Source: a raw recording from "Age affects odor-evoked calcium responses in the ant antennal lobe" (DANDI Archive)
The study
The authors image calcium in the antennal lobe of living clonal raider ants (Ooceraea biroi), about two weeks or two months old (nurse-like or forager-like), to ask whether odour coding differs with age. Ants received five general odorants or two alarm pheromones, at 3% or 48% in paraffin oil, or the oil alone.

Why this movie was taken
It is one of many recordings in that comparison, not chosen for what it shows. A 20-day-old worker from the younger group received 48% ethylpyrazine, a general odorant, triggered from 2.4 to 7.4 s. GCaMP6s, in Orco-positive olfactory sensory axons in the glomeruli, brightens when calcium rises. Right lobe; up is lateral, right is anterior. Top: mean of 4 planes, 25-70 µm deep; bottom: 85-130 µm. Left: fluorescence, contrast set separately for each row. Right: change from the first 3 volumes (dark grey none, brighter a rise, black a fall). 40 volumes, 1.21 s apart, 0-47.18 s; 0.385 µm per pixel. Only 8 of 33 planes are used, so some glomeruli are missed. Aligned in x and y only: depth shifts can cause flicker or mottling, and bleaching slow dimming.

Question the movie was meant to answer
Does calcium in the glomeruli change around the ethylpyrazine stimulus, and if so where, when and for how long?

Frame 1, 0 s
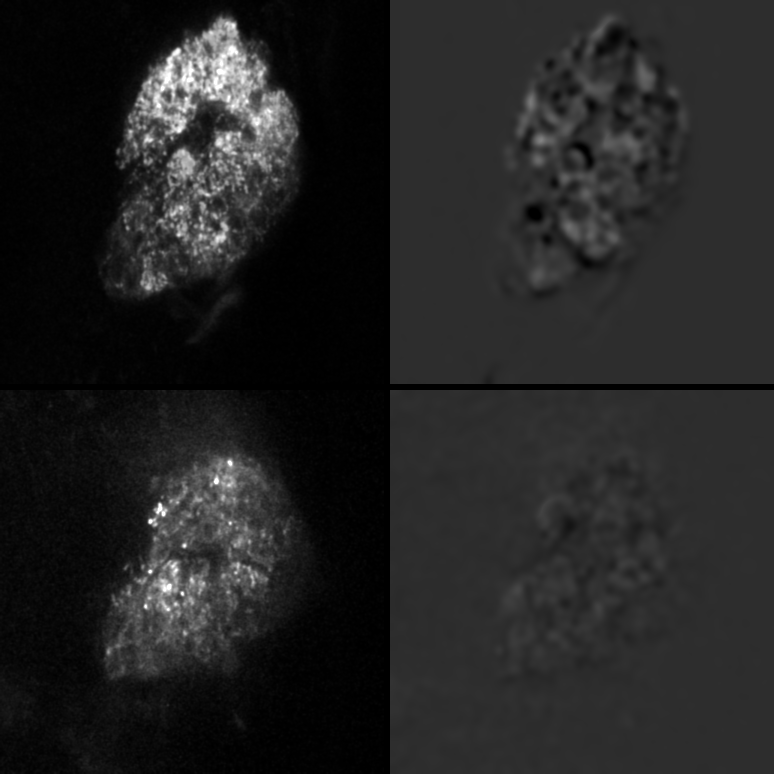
Olfactory sensory neurons in the ant's antenna send their axons into the antennal lobe, where axons from neurons thought to share a receptor converge on one glomerulus and synapse onto projection neurons and local interneurons. Clonal raider ants have roughly 500 glomeruli, known from other work. Odorant binding to a receptor-Orco channel depolarises the neuron; spikes reach its terminals and open voltage-gated calcium channels, driving transmitter release. GCaMP6s therefore reports the sensory input to the lobe, not its output. A general odorant such as ethylpyrazine should recruit only glomeruli whose receptors bind it, and the test is which ones, and for how long.

Odour is still 2.4 s away, and the terminals are at rest. Resting GCaMP6s fills the shallow lobe with granular, densely packed axon endings around a dim core, probably neuropil or tracts with few Orco-positive terminals. Deeper, the signal is weaker and punctate, some of that loss probably from scattering by the overlying tissue. The change map shows fine light and dark mottling with crescent-shaped edges, strongest in the shallow planes; because this volume belongs to its own baseline, that pattern fits slight tissue movement better than firing. No glomerulus shows a convincing calcium rise.

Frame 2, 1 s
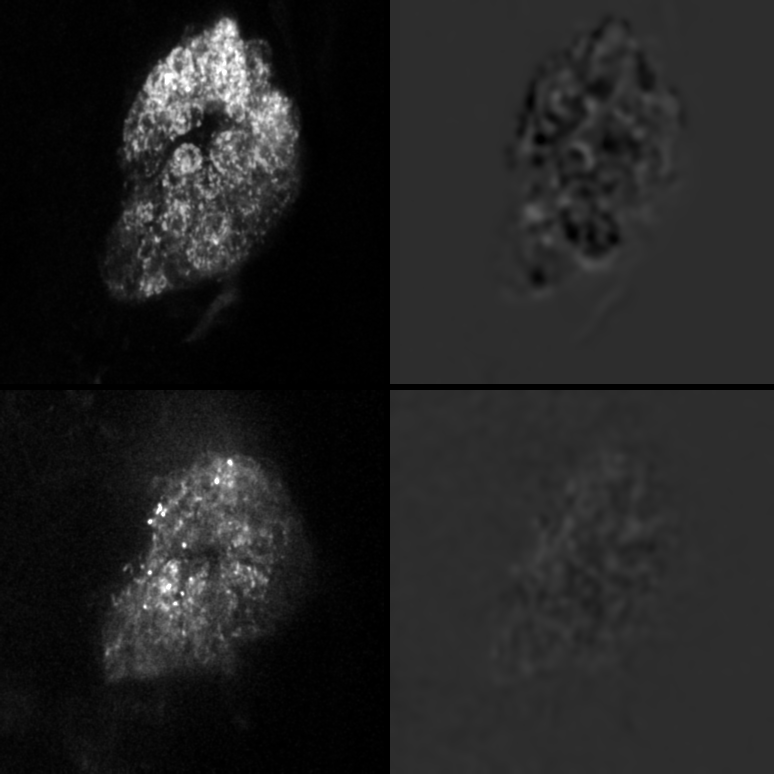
The sensory terminals are still at rest, with odour about 1.2 s away. What changed is probably which depth of the shallow lobe is being sampled: the glomerulus beside the dim core, a fairly even disc before, now has a bright rim around a dimmer centre, and several neighbours show similar outlines. In honeybees and other Hymenoptera, sensory axons end mainly in a glomerulus's outer shell, so a section grazing the cap looks filled and one nearer the middle looks like a ring.

The change map supports movement over firing. The dark crescent on that glomerulus's anterior-lateral edge has turned bright, and a medial patch has swapped from mostly light to mostly dark, whereas firing should brighten a whole glomerulus without a matching dark edge. Muscle contraction or haemolymph pulsation in the living head could cause this. The deep glomeruli barely change, so no calcium rise is evident, and the shallow flicker sets the size a real response must exceed.

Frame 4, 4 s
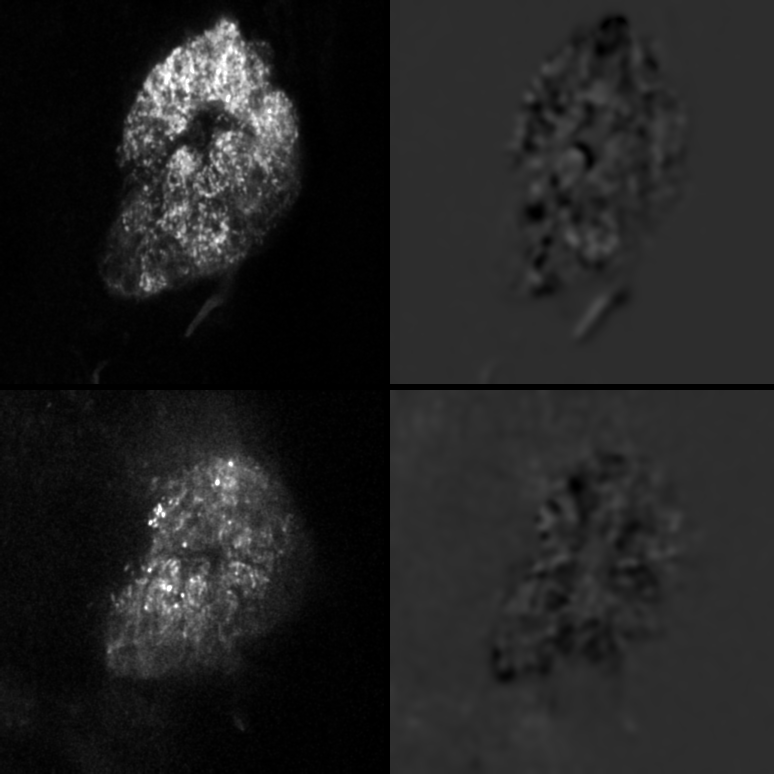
The ethylpyrazine valve has been open for about 1.2 s, but no glomerulus yet shows a calcium rise distinguishable from movement. At 2 s, around valve opening, the lobe still resembled its earlier state. By 4 s it has shifted, probably mostly in depth, back toward the position of the first volume. The glomerulus beside the dim core has lost its ring and looks filled again, with the dark crescent back on its anterior-lateral edge. The medial patch has returned from dark to light, so its brightening is not evidence of odour input.

A thin process just medial to the lobe, perhaps an axon bundle, looks sharper and brighter with a dark end, as expected if it slid through the sampled planes. The deep glomeruli now join in, with mixed light and dark patches, so the displacement probably reaches further down. The ant may have moved in reaction to the stimulus, but similar shifts preceded it. Odour travel time and GCaMP6s's slow rise could still delay or hide a weak response.

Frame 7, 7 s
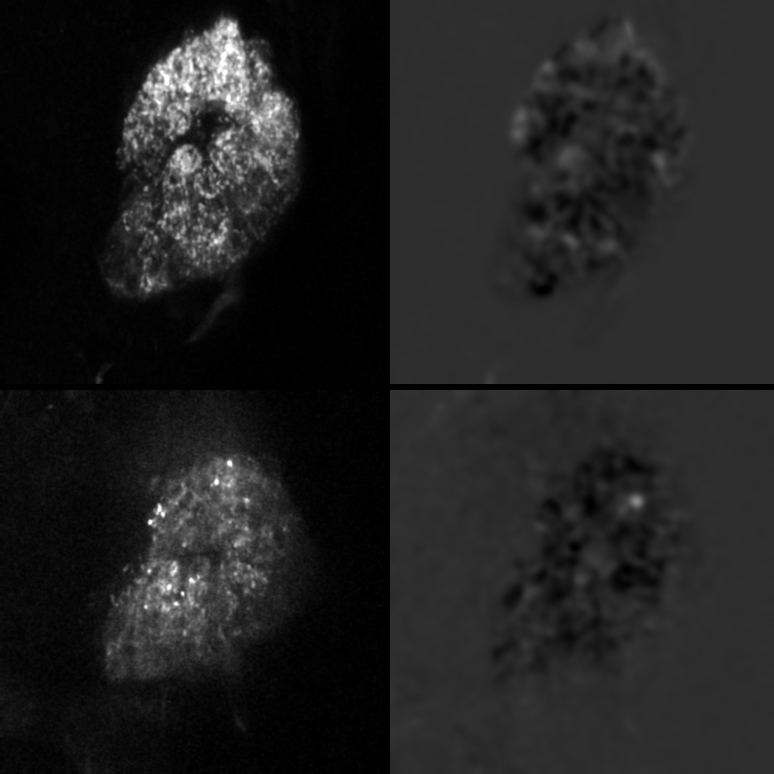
One small deep site in the anterior-lateral lobe is now the first plausible odour response: the sensory terminals there probably carry rising calcium as ethylpyrazine opens their receptor-Orco channels. The spot is barely above the mottling at 5 s, faint but distinct at 6 s and clearly brighter at 7 s, just before the valve closes. Its compact shape and growth at a fixed place fit repeated spiking in axons converging on one glomerulus, or part of one. Odour travel time and slow GCaMP6s could explain why it builds over seconds after valve opening.

Movement remains a rival. Between 6 and 7 s the shallow lobe shifted again: the glomerulus beside the dim core regained its ring and the medial process faded. The spot's earlier appearance favours calcium, but the shift may exaggerate its latest gain. Most other deep glomeruli look slightly darker, probably from depth change or bleaching, so any recruitment is sparse in these planes.

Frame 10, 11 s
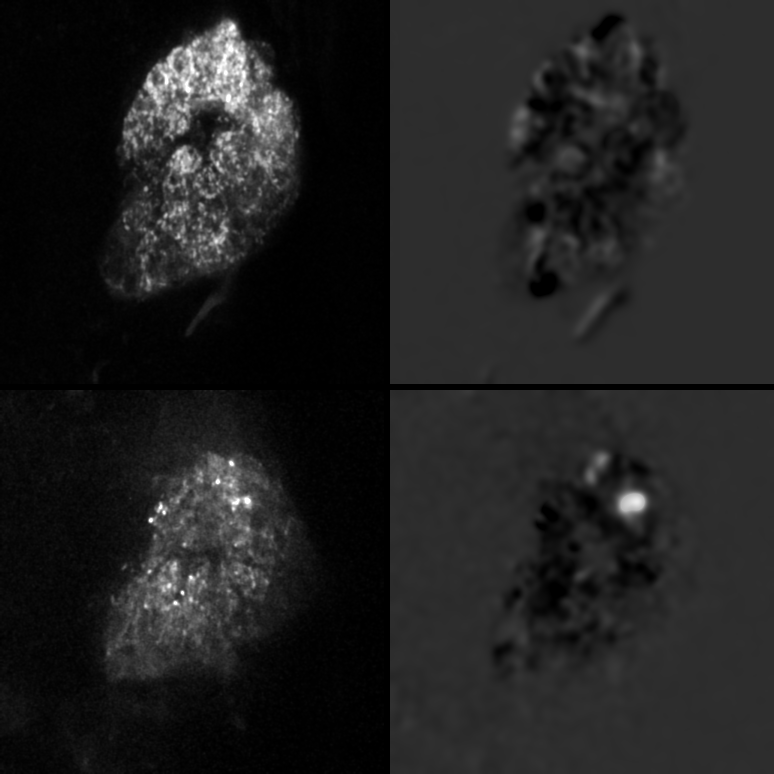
Ethylpyrazine is now strongly driving the sensory axons of one deep glomerulus in the anterior-lateral lobe, which settles the doubt at 7 s in favour of calcium. Fluorescence there is about twice its resting level by 8 s and still climbing at 11 s, to about 2.8 times. Bright puncta, probably clusters of terminals, now stand out there in the fluorescence too. The medial process and the shallow mottling flicker as before, but neither follows this sustained climb.

The valve closed at 7.4 s, so the neurons probably kept firing on late-arriving or lingering odour. GCaMP6s's slow kinetics add to the delay but probably cannot alone explain over 3 s of rise.

A weaker pair of spots near the lateral tip, posterior to the main site, is clear by 10 s and stands about 50% above rest at 11 s. Its smooth climb over several volumes suggests axons with less sensitive receptors joining in, though its dark neighbour leaves movement possible. At the anterior edge of the shallow lobe another patch is about 20% above rest while glomeruli around it dim, so sensory input there is plausible but still close to the flicker. The rest of the deep lobe's slight darkening could be bleaching, depth shift or inhibition.

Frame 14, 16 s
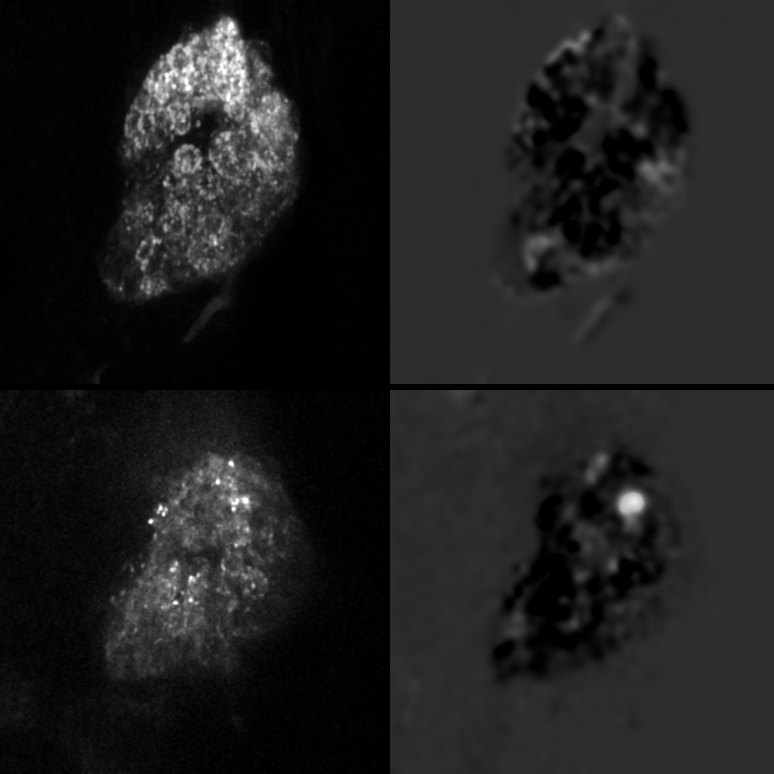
Calcium stays high in the sensory terminals of the same anterior-lateral glomerulus, so its response has become a plateau, at about 2.6-2.8 times resting fluorescence, outlasting the odour pulse by over 8 s. GCaMP6s alone should have decayed visibly by now, so the axons are probably still firing, driven by lingering ethylpyrazine or by receptors that shut off slowly. Slow calcium clearance after such strong drive could contribute. The site becomes slightly rounder, with a faint medial extension, but does not spread across the lobe.

The lateral-tip pair peaks at 12 s and by 16 s has lost about a third of its rise. That smooth course, unlike the flicker, strengthens the case for a second, weaker and briefer odour input.

A shallow glomerulus at the anterior edge probably also receives odour input: its terminals reach about 30% above rest by 12-16 s while most of the shallow lobe dims, and they stay up through changes of sampled depth. A posterior-medial deep spot peaks at 13 s and then fades beside dark patches, so it is probably movement.

The deep lobe darkens abruptly between 13 and 15 s, too fast for bleaching alone. At 16 s shallow glomeruli show crisp rings with dark centres, as expected from a depth shift. Presynaptic inhibition, known in flies, cannot be excluded.

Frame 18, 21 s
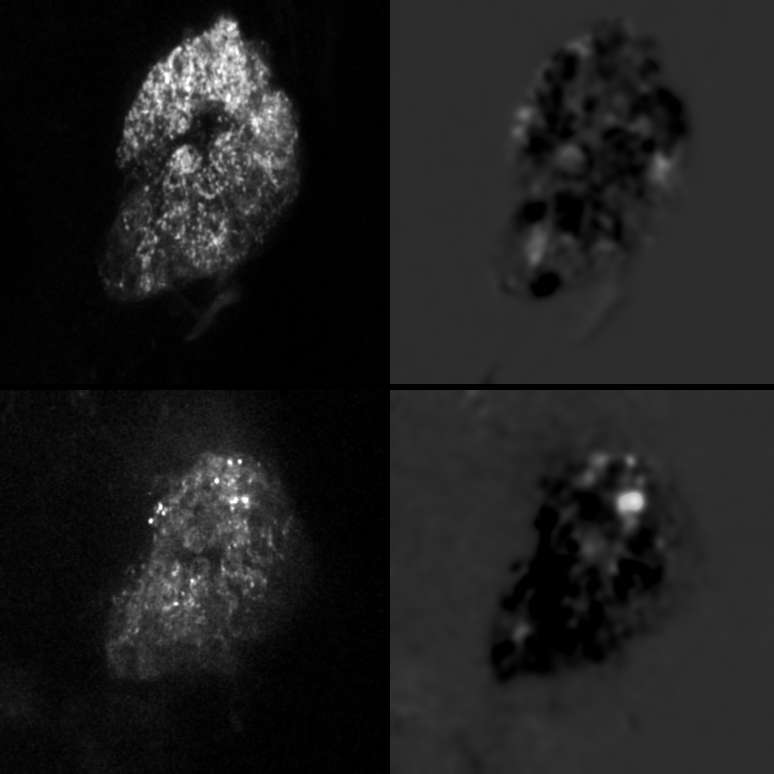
The sensory axons of the anterior-lateral glomerulus still hold high calcium more than 13 s after the valve closed; the plateau swings with sampled depth but shows no steady decay. Its medial border flattens by 21 s, perhaps as weaker terminals there decline or as the sampled depth changes. Such persistence makes continuing drive more likely than GCaMP6s decay alone, though this movie cannot separate lingering ethylpyrazine from slow receptor shut-off.

The lateral-tip pair also persists, somewhat below its peak, supporting a second, weaker response. The shallow anterior glomerulus stays about 30-40% above rest in both ring-like and disc-like views of its neighbours, so its rise does not simply follow depth and is probably a third sensory input.

Two small spots lateral to the main site, anterior to the pair, emerge around 18 s and remain at 21 s. They lie near bright puncta and appear over 10 s after odour offset, so terminals moving into the sampled planes are likelier than late recruitment.

The deep lobe lightens partly by 19 s, then darkens again within one volume as shallow rings blur into filled discs. That reversal favours movement over steady presynaptic inhibition. A posterior-medial streak also fades, so it is probably not odour input.

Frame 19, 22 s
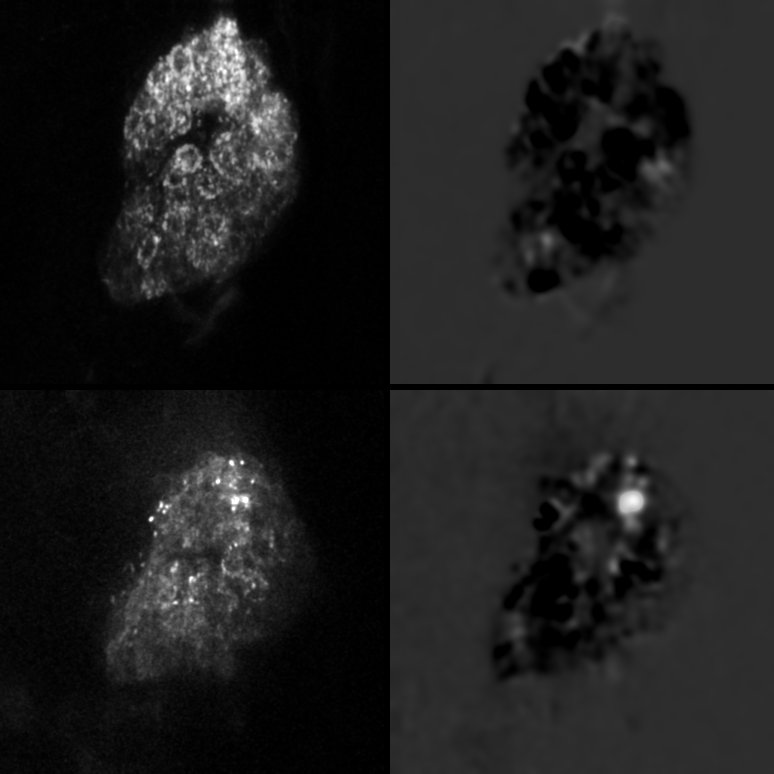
The sensory axons of the anterior-lateral glomerulus keep calcium high more than 14 s after the valve closed, so the plateau has not begun a clear decay. Its medial border, flattened at 21 s, is rounded again and its centre brighter. That one-volume recovery makes the flattening a change in sampled depth, not weaker terminals dropping out. The faint medial extension and the two later spots persist with altered shapes. The lateral-tip pair remains above rest but continues to weaken, as if its axons are losing their drive sooner.

The shallow lobe has shifted again. The glomerulus beside the dim core goes from a filled disc to a crisp ring, and its slight brightening turns dark, as do neighbouring glomerular centres. Meanwhile the posterior deep lobe lightens slightly. Such abrupt, opposite changes fit hollow glomerular cores moving into the shallow planes better than bleaching or lobe-wide presynaptic inhibition.

The shallow anterior glomerulus stays nearly 30% above rest through this same shift, while its neighbours turn dark. A depth change that dims the surrounding glomeruli is a poor explanation for it, so its sensory terminals probably carry a weak odour response.

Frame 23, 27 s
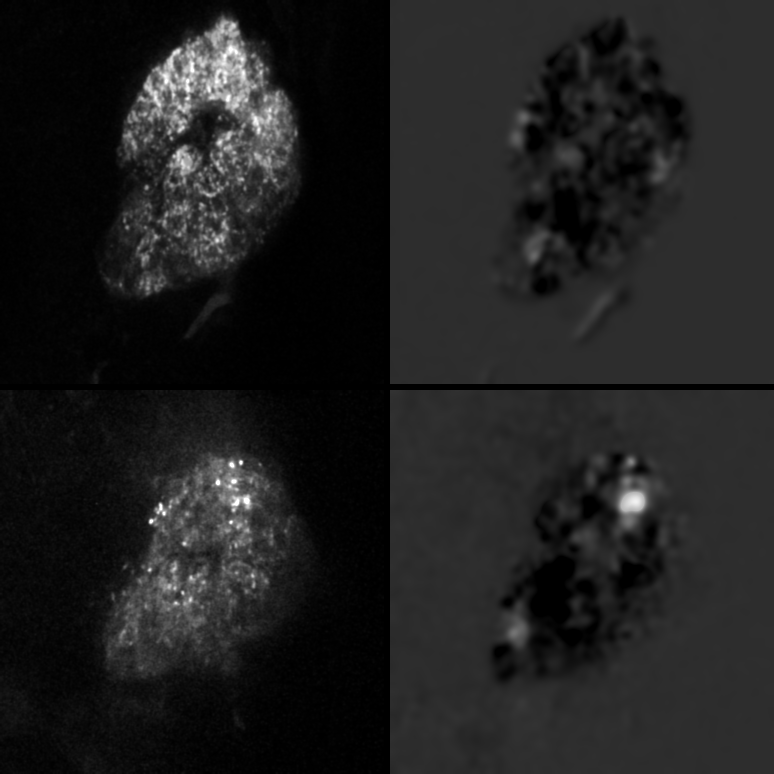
The sensory axons of the anterior-lateral glomerulus keep calcium high about 19 s after the valve closed, with no decay larger than the volume-to-volume flicker. The plateau holds through 23-27 s, so continuing drive, whether from lingering ethylpyrazine or slow receptor shut-off, remains likelier than GCaMP6s decay alone. Its medial border is flattened again at 27 s, just as the shallow glomerulus beside the dim core turns from ring to filled disc. The same pairing at 21 s supports a sampled-depth effect.

That shift comes mostly between 25 and 27 s. The broad dark patches over shallow glomeruli break into finer mottling, a recovery that bleaching cannot produce; some remaining darkness could still be bleaching. The medial process had already sharpened by 25 s, so it and the glomeruli do not move in strict step.

The lateral-tip pair has sunk to about 20% above rest, less than half its peak, so its axons appear to be recovering while the main site is not. The brighter spot just anterior to the pair is the one that came in around 18 s and is probably a punctum in the sampled planes. The shallow anterior glomerulus remains about 20-40% above rest. A posterior-medial deep patch brightens beside dark neighbours and has come and gone before, so it is probably movement.

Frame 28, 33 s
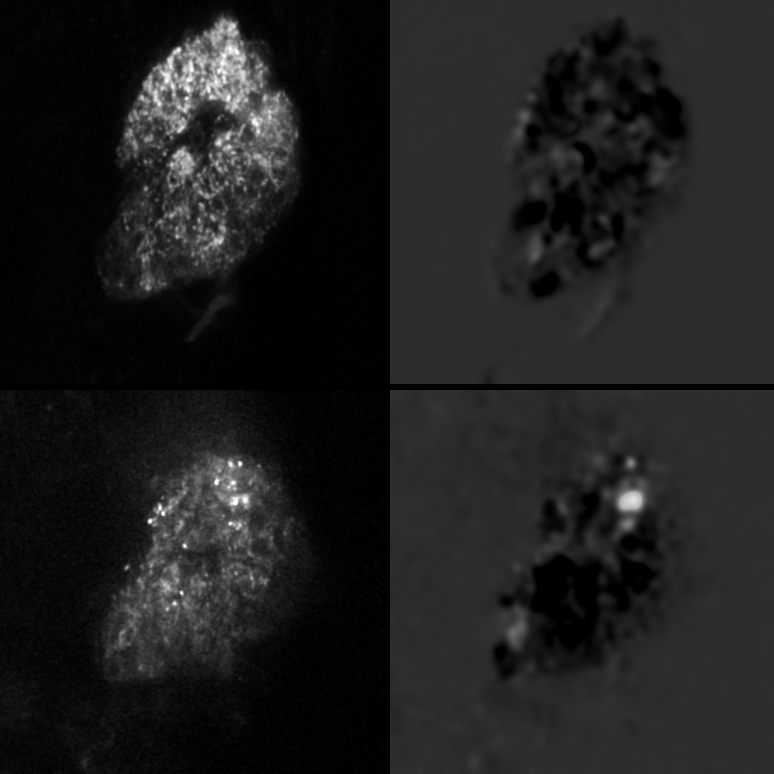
The sensory axons of the anterior-lateral glomerulus still hold high calcium about 25 s after the valve closed, but the plateau is probably starting to sag. Fluorescence there slips in each volume from 27 to 33 s, from about 2.9 to 2.5 times rest, while mean deep-lobe brightness changes little. The end level lies within the earlier flicker, but the steady run is unlike it. Such slowness would fit odour clearing gradually or receptors shutting off slowly, rather than a sharp end to firing; a local depth drift remains possible.

The weaker inputs are fading faster. The lateral-tip pair is almost back to rest, and the shallow anterior glomerulus drops from about 35% to 10% above rest. Axons there were probably driven nearer their threshold, so they would fall silent first as odour clears.

The faint medial extension now stands apart as its own weaker spot, with a dim gap between. It may be a neighbouring glomerulus with weaker input or a separate terminal cluster, though a depth shift could also open such a gap. The later spot anterior to the pair persists, while the patch between it and the main site weakens.

The central deep lobe darkens again from 30 s, while the shallow glomeruli flicker and the medial process fades by 33 s. Depth shift on top of slow bleaching is likeliest; inhibition remains unproven.

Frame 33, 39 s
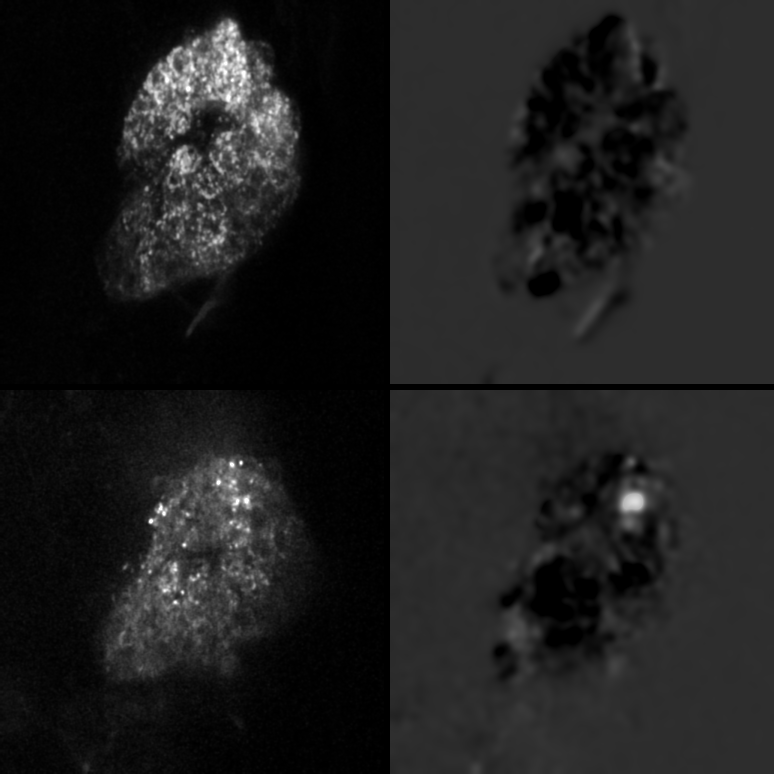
The sensory axons of the anterior-lateral glomerulus still hold high calcium almost 32 s after the valve closed. Fluorescence dips to about 2.2 times rest at 38 s and rebounds to about 2.6 in the next volume, so that dip is probably depth rather than clearance. The average over this stretch nevertheless lies somewhat below the earlier plateau, consistent with a slow, partial sag. Persistent calcium probably keeps promoting transmitter release, although the movie does not report the lobe's output.

The medial spot blurs back toward the main site, so the gap at 33 s is not dependable evidence of a separate glomerulus. The lateral-tip pair has returned to rest, completing a rise and gradual fall that lasted roughly 25 s. Its axons therefore stop responding while the main site stays active, as expected if less sensitive receptors lose a fading odour first, or if the main site's receptors shut off more slowly. The later spot just anterior to the pair remains but dims.

The shallow glomerulus beside the dim core brightens slightly and loses it again as its dark crescent comes and goes, a poor case for late recruitment. The deep centre stays dark, with bleaching and movement still likelier than proven inhibition.

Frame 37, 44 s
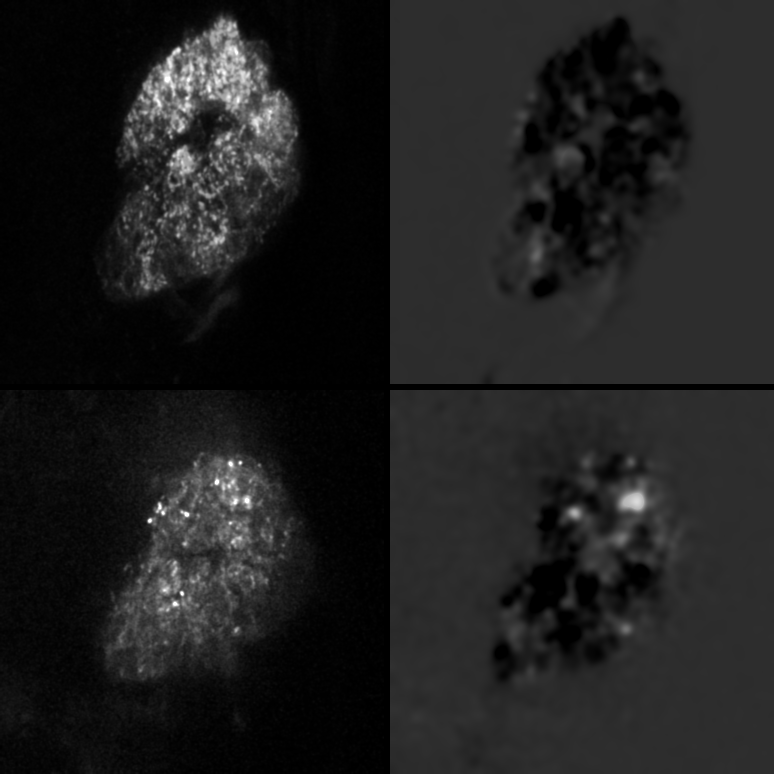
The sensory axons of the anterior-lateral glomerulus still hold high calcium more than 36 s after the valve closed. Their brightest part is about as strong as at 39 s, though below the level of the first 20 s, and although the site narrows to a wedge, this resembles earlier depth-related reshaping rather than clearance. The site dims in step with the general deep darkening at 41 s and recovers with it, so its source, lingering drive or slow recovery, is still acting.

A spot posterior to it, faint at 39 s, jumps at 40 s, holds for two volumes and jumps again at 44 s, to almost twice its resting brightness. Steady growth at a fixed place favoured calcium at 7 s, but these steps coincide with a bright punctum while the medial process fades and the lobe shifts. Terminals moving into the sampled planes are likelier than late odour recruitment; spontaneous firing remains possible.

The weak spot just medial to the main site has faded and another patch lies further medially, which weakens the case for a second responding glomerulus there. The deep centre darkens until 41 s and then partly recovers, a reversal bleaching cannot produce.

